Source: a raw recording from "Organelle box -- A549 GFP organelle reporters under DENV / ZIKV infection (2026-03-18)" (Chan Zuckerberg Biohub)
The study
Live A549 human lung adenocarcinoma cells, each well carrying one GFP-tagged organelle marker, were imaged in 3D every 6 h on a spinning-disk confocal in two uninfected wells, a Dengue-virus well and a Zika-virus well. With this marker there are 16 uninfected, 8 Dengue and 9 Zika fields.

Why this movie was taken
It is an uninfected control field for comparison with the infected wells; nobody chose it for what it shows. Left panel: GFP-tagged TOMM70, a marker for the mitochondrial outer membrane, as the archive's maximum projection, which may not span the cells' whole depth; gamma 0.7, fixed contrast, the brightest parts can saturate. Right panel: label-free phase of the same field, one plane. Scale 0.353 µm per pixel in the archive's data; fluorescence is reduced in size. Only 4 frames, at 0, 6, 12 and 18 h after the first, so cells can move, divide or detach unseen between frames. Filming began a few hours after virus was added to the infected wells; no dose is given. No correction for bleaching, drift or focus was added. No nuclear or infection channel is shown.

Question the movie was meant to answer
Without virus, what do the cells and their TOMM70-labelled mitochondria look like over 18 h, and does anything change in number, shape, arrangement or brightness?

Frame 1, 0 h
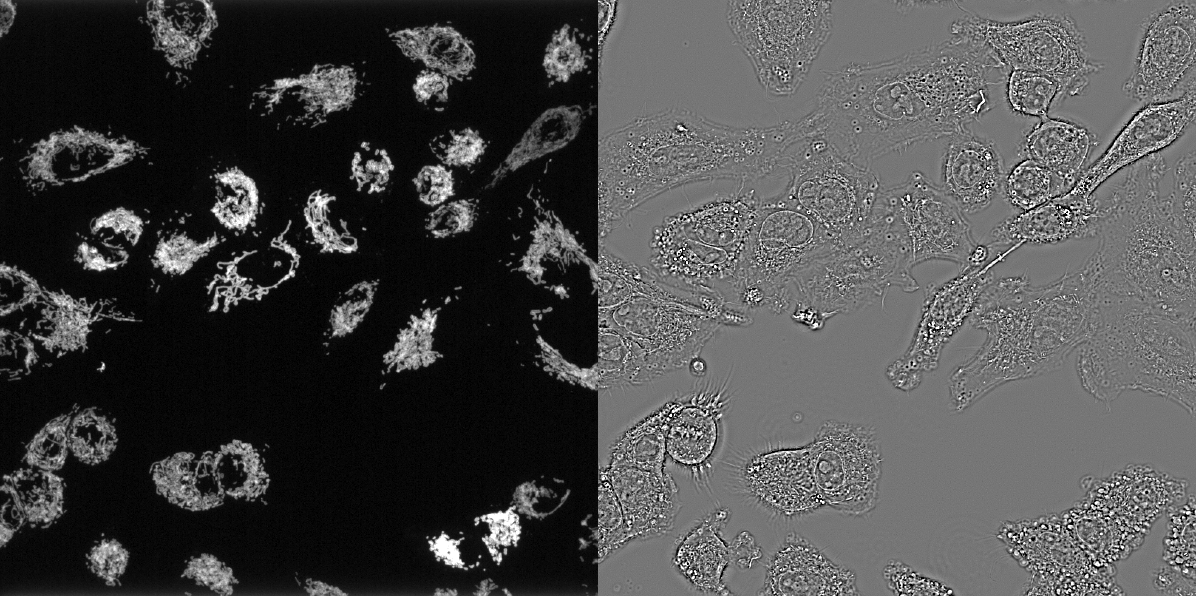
These are A549 lung adenocarcinoma cells whose mitochondria are outlined by TOMM70, an outer-membrane receptor where cytosolic Hsp70 and Hsp90 deliver preproteins, notably metabolite carriers, for import (PMC7583919). The tag reports where the outer membrane lies, not membrane potential or respiration. Mitochondria are normally remodelled by mitofusin/OPA1 fusion and DRP1 fission, and motors move them along microtubules. This uninfected field shows how much that architecture varies without virus, one baseline for judging Dengue and Zika cells.

At the start the culture is subconfluent, with spread cells, tight clusters and roughly a third of the substrate open. Mitochondria crowd around dark nuclei as rings or one-sided crescents, leaving much of the thin outer cytoplasm nearly empty. Network form differs between neighbours: two adjacent central cells, one open and one more bundled, hold long tubules, suggesting fusion outweighs fission there, while most pack shorter elements densely. Label brightness varies too. The two brightest masses, partly saturated, belong to adherent cells packed with refractile granules rather than rounded ones, so high tag expression, local crowding or both are likelier than mitosis.

One rounded cell held by retraction fibres is probably in metaphase. Phase shows a bar across its middle and no nuclear outline, and its short mitochondria ring a gap where that bar lies; DRP1 fragments mitochondria in mitosis, most strongly around metaphase (PMC8595210).

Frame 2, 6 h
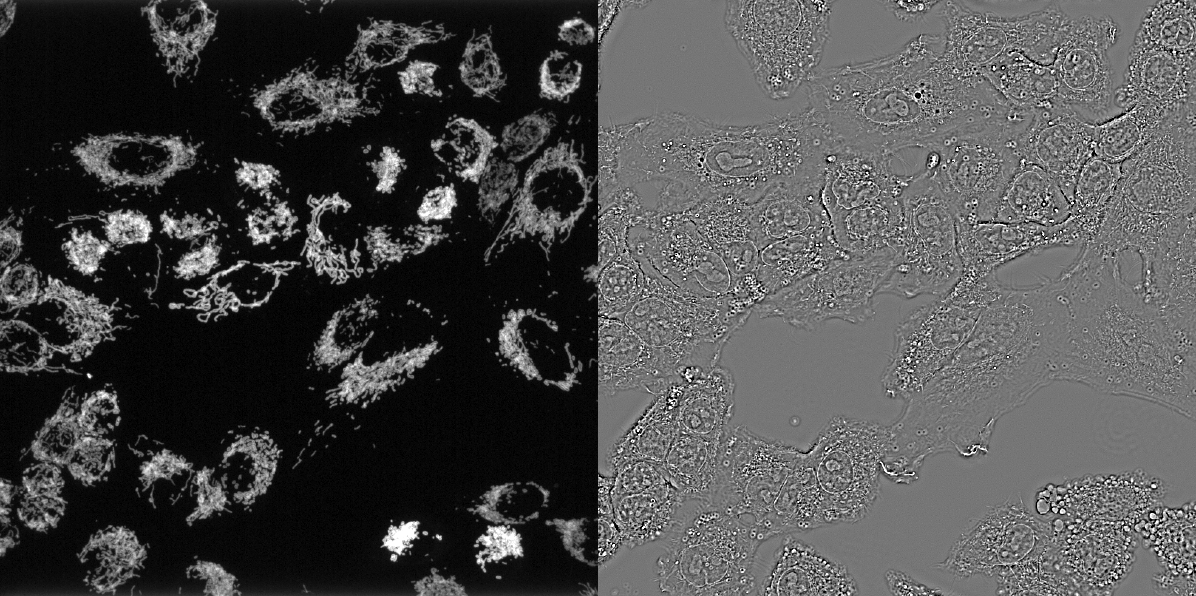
Over these 6 h the uninfected cells spread and multiply: open substrate falls from about 36% to 25% of the field, and visible nuclei rise from roughly 40 to 50 by eye, through probable division and some migration. The metaphase-like cell has been replaced by two adjacent flat cells with re-formed nuclei, which fits completed mitosis, and two small nuclei lie where its larger neighbour held one. A dome-shaped cell with retraction fibres has likewise given way to a flat pair with separate networks. Where one dim spindle-shaped cell lay, two cells share its unusually weak TOMM70 signal, as expected of daughters inheriting one expression level. None of these divisions was itself seen.

Mitochondria follow the changing cell shapes: in several flattening cells, networks open into rings around the nuclei. One cell has sent a broad sheet across the open substrate until it meets cells on the other side, splitting one large gap in two; its ruffled edge is probably driven by actin. Its mitochondria stay mostly beside the nucleus, with few short ones reaching outward.

The two central long-tubule cells keep their long, looping elements beside neighbours with short, dense ones, so network form can last at least 6 h and is not set by crowding alone. The two brightest masses also persist, again arguing against brief mitotic rounding.

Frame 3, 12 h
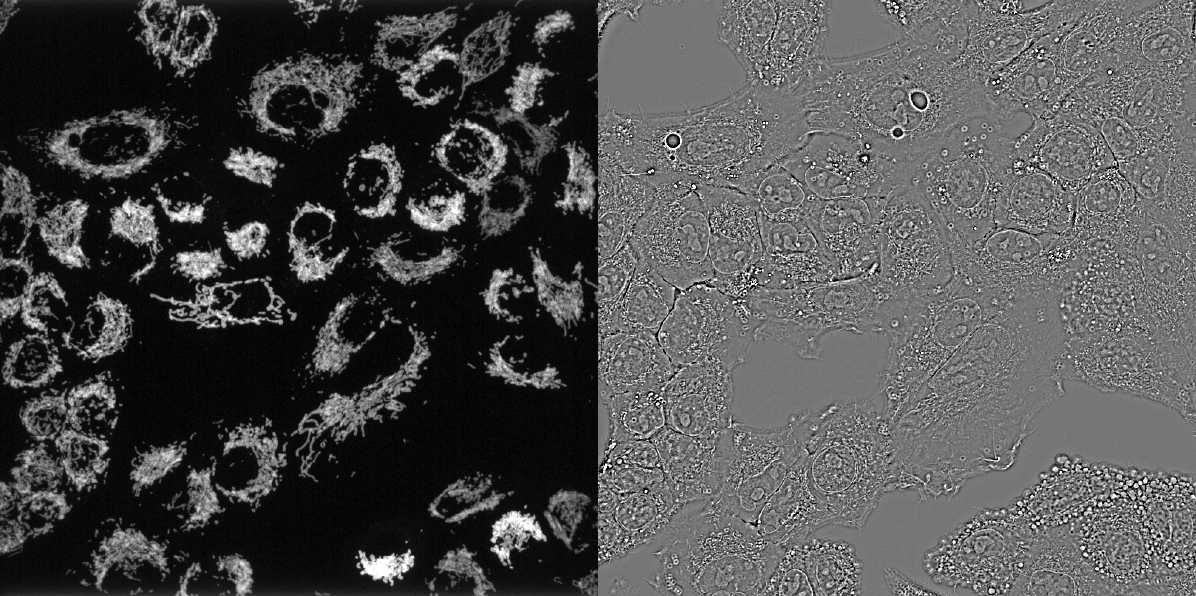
The uninfected monolayer keeps closing: open substrate falls to about 14%, the small gap right of centre is filled, and the central and lower-right gaps shrink by about 40%. Compact mitochondrial clumps open into rings or crescents in several cells, as expected of flattening. In the spread cell bordering the open space at the top, a new boundary separates two nuclei, each with its own mitochondrial ring, so that cell has very probably divided. Near the right edge, two granule-rich crescents replace one large ring and each carries a little over half its TOMM70 signal, which fits division, though migration remains possible. The weakly labelled pair stays dim, supporting an inherited expression level.

Network form is lasting in one cell and labile in another. One central cell keeps its long branched tubules, while the cell that is probably its long-tubule neighbour now packs shorter elements around its nucleus, perhaps through an altered fission–fusion balance or crowding. The broad-sheet cell now extends long tubules into its sheet, where only a few short pieces lay before.

Two spread cells hold large round vacuoles, up to about 5–8 µm, beside their nuclei, where much smaller dark vesicles sat at 6 h; mitochondria skirt them, leaving matching holes. The vacuoles look dark-centred in phase, unlike the bright granules that have filled the lower-right cluster since the start, so these are probably different compartments. Without virus, neither can by itself mark infection.

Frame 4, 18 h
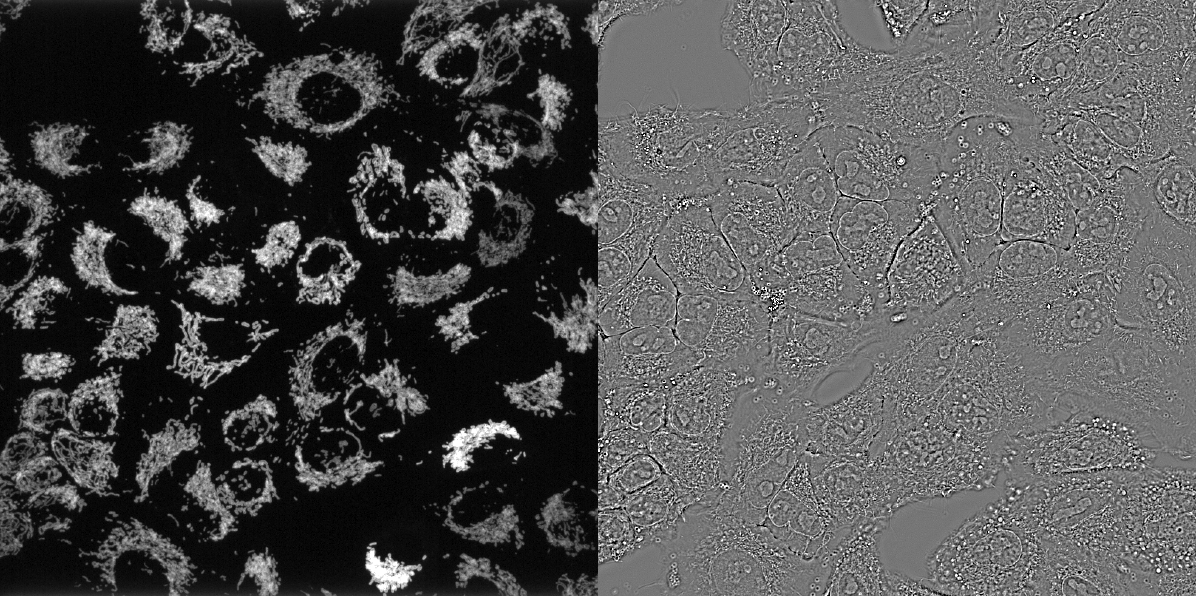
The uninfected cells have nearly sealed the central gap, now about a tenth of its size at 12 h, and greatly narrowed the lower-right one, as spreading, migration and probable division bring the field to roughly 60 nuclei. In one spread cell that held a vacuole, two mitochondrial crescents on opposite sides of paired nuclei replace a single large ring, and each carries about half its TOMM70 signal, as expected if a division shared the mitochondria nearly evenly. A cell whose large round nucleus bordered the central gap is likewise replaced by two small ringed networks, each with about half the former signal. Where the broad-sheet cell carried one long crescent, two smaller networks now lie, possibly its daughters, though incoming neighbours could explain them.

The large vacuoles are gone, and so are the holes they made in the networks. They were therefore transient, and mitochondria refilled the space in the cell that kept a single nucleus.

One of the brightest cells has probably moved about 35 µm out of the granular cluster and stretched, its crescent drawn into a band yet staying bright, so high tag expression explains it better than crowding alone. The long-tubule cell rearranges around its nucleus but keeps long elements.

Over 18 h, cell number and mitochondrial arrangement change. Total TOMM70 signal rises with the area of network, while brightness within the networks hardly changes. Infected wells must be judged against this variability.

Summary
TOMM70, an outer-membrane receptor for imported preproteins, outlines the mitochondria of these A549 cells. Motors position mitochondria along microtubules, and fusion and fission set their length, so the networks follow cell shape and the cell cycle.

At 0 h the uninfected culture is patchy, with mitochondria crowded around nuclei as rings, crescents or clumps, and one rounded cell is probably in metaphase. By 6 h it and several others have probably divided, and a broad ruffled sheet has bridged the open substrate with few mitochondria in it. By 12 h more clumps have opened around nuclei, long tubules enter the sheet, and two spread cells hold large vacuoles that mitochondria skirt. By 18 h those vacuoles are gone, the central gap is nearly sealed, and two single networks have each been replaced by a pair carrying about half the signal apiece.

One cell keeps long tubules among neighbours with denser, shorter elements, a second loses them, and a few cells remain exceptionally bright. Growth and cell individuality therefore reshape mitochondria without virus.

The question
The movie answers partly. Cells stay spread, with perinuclear mitochondria and varied network forms. Open substrate falls from about 36% to 7%, nuclei rise from roughly 40 to 60 by eye, and the area covered by mitochondria rises about 1.7-fold. Arrangement changes as clumps open into rings and crescents and as cells divide. Mean TOMM70 brightness within the networks falls only about 7%, mostly by 6 h, and I see no field-wide fragmentation or elongation, but saturation in the brightest cells, uncorrected focus and a projection that may miss cell depth limit that judgement.

Division, migration and lineage are inferred across 6 h gaps. Two other control fields, one from this well and one from the second, also fill in and keep brightness within about 11%. No infected field was compared, so no viral effect can be read here.

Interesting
1. Long tubules persist in one central cell at every time point, while its probable long-tubule neighbour has shorter elements from 12 h. This could be a bias toward fusion that lasts in one cell and lapses in the other, perhaps from low DRP1 activity or a cell-cycle state. Persistence is fairly sure, identity less so across gaps, and cause unknown. Frequent imaging with a cell-cycle reporter, then DRP1 and mitofusin staining, would test it.

2. Large vacuoles at 12 h exclude mitochondria and are gone by 18 h. Much smaller dark vesicles lay beside the same nuclei at 6 h, so the vacuoles may have swollen or fused from these. They could be macropinosomes or swollen endolysosomes; one host cell probably divided as its vacuole vanished. Transience is sure, origin and identity guesses. Fluid-phase dextran, LAMP1 labelling and minute-scale imaging would test it.

3. The brightest TOMM70 cells lie in or beside a cluster that is granule-rich from the first frame, and at 18 h one granular cell carries a bright band. Granules could be lipid droplets, lamellar bodies or vacuoles, reflecting stress or a distinct clone, perhaps from tag overexpression. The association is weak: dimmer cells there are also granular, two other cells are granule-rich at 12 h without being bright, and one bright cell has few large granules at 6 h. Lipid and lysosome dyes, measured against TOMM70 level in many cells including untagged ones, would test it.

